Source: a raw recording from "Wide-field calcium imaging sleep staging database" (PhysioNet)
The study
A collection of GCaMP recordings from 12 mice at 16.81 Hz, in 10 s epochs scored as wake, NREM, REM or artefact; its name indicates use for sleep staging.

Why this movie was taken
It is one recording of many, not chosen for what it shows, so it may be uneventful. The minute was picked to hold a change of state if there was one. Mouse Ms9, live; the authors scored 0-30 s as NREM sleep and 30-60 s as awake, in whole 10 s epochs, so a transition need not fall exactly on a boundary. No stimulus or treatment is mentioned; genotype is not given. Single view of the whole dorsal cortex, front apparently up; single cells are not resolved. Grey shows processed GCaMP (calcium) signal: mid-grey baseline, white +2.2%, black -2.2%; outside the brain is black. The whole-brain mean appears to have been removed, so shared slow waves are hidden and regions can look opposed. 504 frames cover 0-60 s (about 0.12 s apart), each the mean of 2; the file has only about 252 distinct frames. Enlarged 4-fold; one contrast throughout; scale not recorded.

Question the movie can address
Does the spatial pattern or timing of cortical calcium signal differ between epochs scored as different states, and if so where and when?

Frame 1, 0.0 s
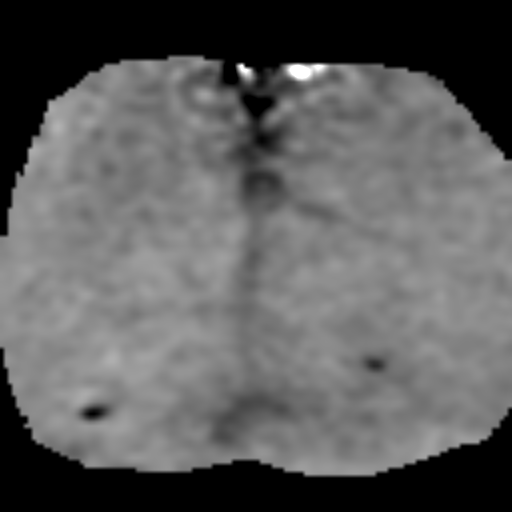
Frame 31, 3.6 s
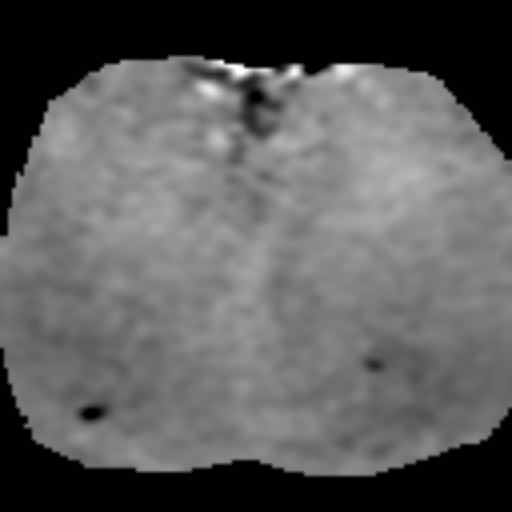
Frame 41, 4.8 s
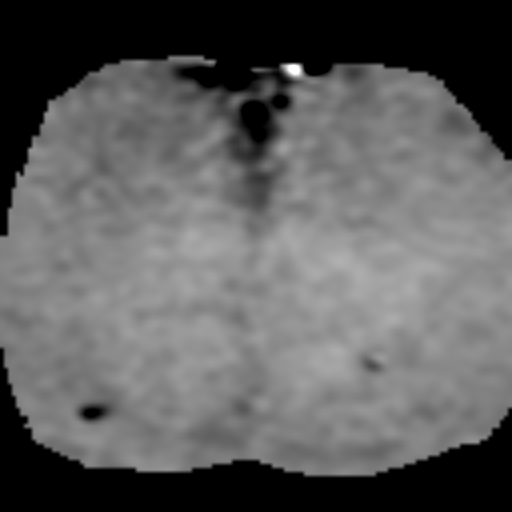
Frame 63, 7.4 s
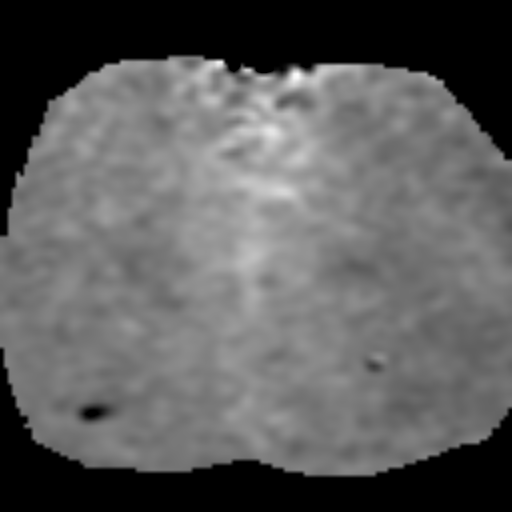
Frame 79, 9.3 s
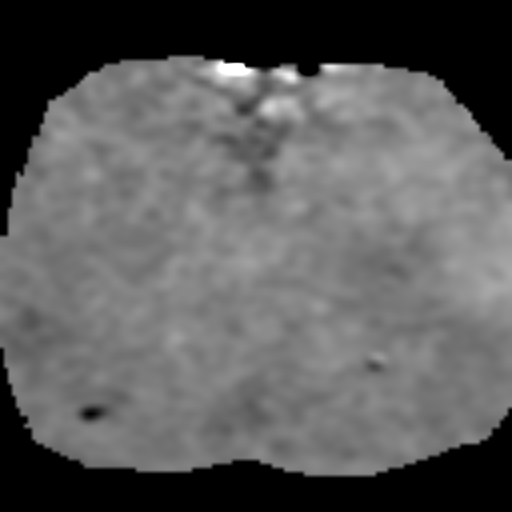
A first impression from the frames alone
Anterior cortex repeatedly passes its relative activity to central, then more posterior, cortex over about a second, in both scored states. Motor and anterolateral cortex leads and then falls as paired central patches rise (clearest at 15.7-17.6 s; also 3.6-4.8, 9.5-10.5, 13.7-15.3, 48.0-48.9 and 53.7-54.5 s). The summary gives a lag of about 0.8 s in scored NREM (correlation 0.54) that weakens to chance from 37 s. Intermediate positions occupied in turn argue against one standing pattern changing sign. Slow waves are known to travel. A route that persists into scored waking but loses regularity is less expected, and suggests that arousal loosens the timing while leaving the path in place. With the mean removed, successive separate rises could mimic travel.

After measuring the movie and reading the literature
Front-to-middle activity lag in one mouse's cortex
In one mouse, in three of three separate minutes, the front of the brain's surface tended to become relatively active about 1 second before the middle; whether activity really travels between them, and whether waking loosens the timing, is not established, and front-to-back spread of slow activity is already known in mice.

What the claim most needs cannot be tested here: the signal before mean removal, and EEG. Two tests that could be run went against it. Seeded from the front, the delay does not grow steadily along the cortex; it is near zero over the front block and then jumps to 0.8-1.5 s, in three of three movies of this mouse, with a single in-between row on the left. And pooled over those movies, front peaks are followed by a central peak equally often in NREM (18 of 32) and wake (9 of 16).

What is seen is an order in time. In mouse Ms9, relative activity at the front rises before paired central patches, probably limb and trunk somatosensory cortex (placement inferred). In this movie the lead is 0.95 s (r 0.50, asymmetry p=0.004), and 11 of 15 front peaks are followed, against 5.7 expected. Two other minutes of the same mouse agree by correlation (p=0.004, 0.023); by event count one agrees (p=0.022) and one does not (p=0.12). The onward step to posterior cortex is weak (r 0.20-0.33), and no direct front-to-back lag was found.

None of three other mice shows it. Adding the Ms9 traces back shows that the test would usually have found it in Ms3 (26 of 30), less often in Ms10 (12 of 30), and hardly ever in Ms8 (2 of 30). The finding therefore belongs to one animal.

Mean removal makes front and back look opposed, but cannot alone make one lead: simulated standing patterns gave no asymmetry. It may still distort delays, and a shared event decaying at different rates could imitate the lag, though with a weaker central signal than seen. Averaging two frames (0.12 s) is too short to matter, which is inference. The minute was chosen to contain a state change.

That arousal loosens timing is not established. Lagged correlation is 0.41 in 11 NREM and 0.24 in 7 wake epochs, p about 0.08, while asymmetry (p=0.34) and pooled events do not differ. That the order persists in wake has modest support: six of seven epochs positive.

The nearest paper opened, PMC5648115, reports front-to-back calcium activity under anaesthesia, fading on waking, within 0.16 s. PMC5401891 and PMC10015011 report conserved motif directions and broader directions on waking. What remains new is a slower, stepped order in one naturally sleeping mouse. Lag maps before mean removal across the 12 mice would decide.

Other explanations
(a) Shared slow event with slower regional decay, or leftover blood signal, then mean removal; about 20%. For: simulated decay gradients of 1-2 s give lags of 0.7-0.95 s with no travel; the record does not describe blood-signal correction. Against: those runs give central/anterior amplitude of 0.29-0.45 (up to 0.54 at 4 s), whereas whole movies give 0.93, 0.81 and 0.91. The simulation used full-width bands, so the comparison is rough, and it predicts a graded delay, which I did not test.

(b) Continuous travelling wave; about 15%. See best explanation; the stepped delay is against it.

(c) Mean-removal artefact or standing pattern changing sign; about 3%. It acts within one instant and gave no asymmetry in simulation. It does produce the opposition of front and back, and could distort delay and the step.

(d) Duplicate frames, saturation (0.18%) or midline flicker; about 2%.

(e) State difference by chance or by selection of this minute: about 65%. The main movie is where the finding was made; in the other two alone, NREM 0.37 (n=8) against wake 0.22 (n=4).

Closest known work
Nearest: PMC5648115 (opened), GCaMP6 wide-field imaging in mice. Under ketamine/xylazine, delta-band activity goes from front somatomotor to visual/parietal cortex in about 160 ms; the delay map deteriorates as a mouse wakes. Same: direction, kind of signal, weakening toward waking. Differs: anaesthesia not natural sleep; delays measured without mean removal; several-fold shorter delays.

PMC5401891 (opened): voltage imaging; somatosensory/motor-to-visual motif; directions conserved across anaesthetic depth, incidence and speed change.

PMC10015011 (opened): on waking, directions broaden and hemisphere-wide waves lessen; local waves peak near 3 mm/s.

PMC6284571 (opened): global calcium waves in which different areas are active at different wave phases. Its primary paper PMC4988587 could not be opened.

PMC9653484 (opened): cortex-wide calcium in natural sleep organised along the front-back axis; no directional lag in the passages read.

PMC11116703 (opened): anaesthesia depth and wake by component analysis; the passages read report no such lag.

Left as new: a roughly 1 s stepped front-to-central order in one naturally sleeping and waking mouse.

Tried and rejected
Rejected: duplicate frames and saturation; midline flicker and specks, masked; standing pattern plus mean removal. Fast travelling waves: 0.05-0.5 s traverses gave lags of 0-0.12 s without noise; with noise, the 0.05-0.1 s runs scattered to 0.48-0.6 s but with r of only 0.14 and no asymmetry, so they do not explain the data. Bands: the front leads most clearly at 0.1-0.5 Hz (73-114 degrees); at 0.5-2 Hz front and centre are near antiphase (148-180 degrees), direction ambiguous; at 2-4 Hz coherence is below 0.1. Against my first reading: the graded delay failed the front-seeded test; fc4 failed the event count; the loss of direction in main's wake events (5 followed, 5 preceded of 8) did not hold when pooled (9 followed, 6 preceded of 16).

